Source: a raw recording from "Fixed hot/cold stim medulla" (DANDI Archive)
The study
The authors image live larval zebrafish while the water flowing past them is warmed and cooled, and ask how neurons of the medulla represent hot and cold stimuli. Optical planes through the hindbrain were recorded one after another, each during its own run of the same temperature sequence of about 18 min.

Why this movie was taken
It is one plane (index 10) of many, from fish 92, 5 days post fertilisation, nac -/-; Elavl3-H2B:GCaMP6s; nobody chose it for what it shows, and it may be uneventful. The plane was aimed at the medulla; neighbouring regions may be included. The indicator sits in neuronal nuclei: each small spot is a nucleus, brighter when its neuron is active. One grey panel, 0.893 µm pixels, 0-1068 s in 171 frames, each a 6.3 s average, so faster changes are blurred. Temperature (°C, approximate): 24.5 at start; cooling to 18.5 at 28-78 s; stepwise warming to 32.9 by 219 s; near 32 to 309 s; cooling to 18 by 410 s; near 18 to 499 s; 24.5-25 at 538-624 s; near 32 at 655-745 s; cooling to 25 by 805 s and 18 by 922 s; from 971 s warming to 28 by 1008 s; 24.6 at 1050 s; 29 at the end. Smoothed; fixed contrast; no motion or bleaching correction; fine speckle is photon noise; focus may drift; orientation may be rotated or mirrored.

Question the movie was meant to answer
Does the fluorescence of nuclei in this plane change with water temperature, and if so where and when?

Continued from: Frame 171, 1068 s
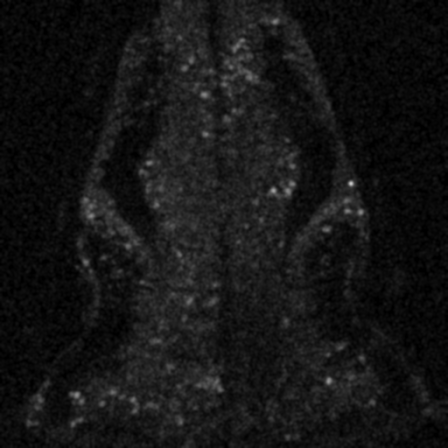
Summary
In other work, trigeminal thermosensory neurons send skin temperature into the zebrafish hindbrain, where neurons encode heat, cold or change and shape swimming. Here nuclear GCaMP6s shows a sparse resting pattern at about 25 °C: paired medial groups near the taper and some bulge-edge cells (0 s, 547-616 s).

Three deep coolings recruit the lobes, pockets, bulge and medulla, strongest near their ends (57-75, 390-415, 892-930 s). The signal wanes on the second and third cold plateaus (421-452, 942-974 s), and rewarming removes more (88-107, 509-521, 974-986 s). This fits adapting cold input, perhaps with arousal.

Bulge-edge clusters are active with warmth (214-314, 685-754, 1005-1011 s), pulsing together on both sides, and weaken during cooling, while medial groups often change oppositely. Outer-band rows near the taper light up in heat, strengthen as cooling begins and go silent later (239-377, 697-823 s).

Brief bilateral bursts fill the bulge and outer bands at 113, 364, 628 and 999 s with one repeated layout, unlike that of the cold surge. At 628 s nuclei and outlines hold, so these are probably arousal or motor events; movement is evident only at 999 s.

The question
Yes for populations, not for single cells. Nuclear fluorescence changes with temperature, and the pattern repeats. Cold-phase signal rises in the lobes, pockets and medulla (69, 402-415, 911-930 s), with in-place brightening clearest at 390-402 and 892-911 s. Cooling equally fast but only to 25 °C (745-805 s) gives no surge, so cold level matters more than rate. Heat-phase signal rises at both bulge edges (245-314, 685, 729, 1011 s) and fades on cooling (327-346, 754-798 s). Medial groups dim with warming (144-201, 635-641, 1055-1062 s), but some stay bright in heat at 685 s.

Depth shifts recur in heat and deep cold, most at 214-226 and 415-421 s, but do not create the cold surge: at nearly the same level the bulge is about three times brighter at 415 s than at 220 s. Tuning of single cells is not established. Bulge-edge cells were also bright at 24.5 °C at the start, and behaviour was not recorded. A broad hindbrain calcium surge also occurs in larvae cooled to 11 °C and may be physiological rather than sensory [PMC8996001]; that remains open here.

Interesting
1. The bulge edge contains nuclei active in warmth, in cold (402-433, 892-911 s) and at the start. It could mix heat and cold cells, or hold cells answering any departure from a preferred temperature. Confidence in a mixed edge is moderate; in dual-response cells, low. Volumetric imaging with cell tracking and randomised temperature steps would separate these.

2. All four brief bursts come with the water near 24.5-26 °C, whether it has just been warmed (113 s), is cooling (364 s) or is warming (628, 999 s). Another larva given the same sequence shows brief bilateral bursts near three of these times (107, 641-647, 999 s) and a broader rise near 358 s. Passing through, or leaving, the accustomed temperature might trigger a swim or arousal. Confidence that the bursts are neural is fairly high; that crossing this temperature is the trigger, low. Tail recording with ramps crossing other temperatures would test it.

3. Activity is sometimes one-sided under symmetric flow. A bulge group switches on, off and on at 25 °C (565, 591, 616 s), and a column between the pockets is stronger on one side (402, 660, 1043-1049 s). The first could reflect spontaneous turning circuits. Confidence that its signal fluctuates is high, but its role is a guess; tilt may explain the column. Tail recording and imaging of tilted planes would test both.

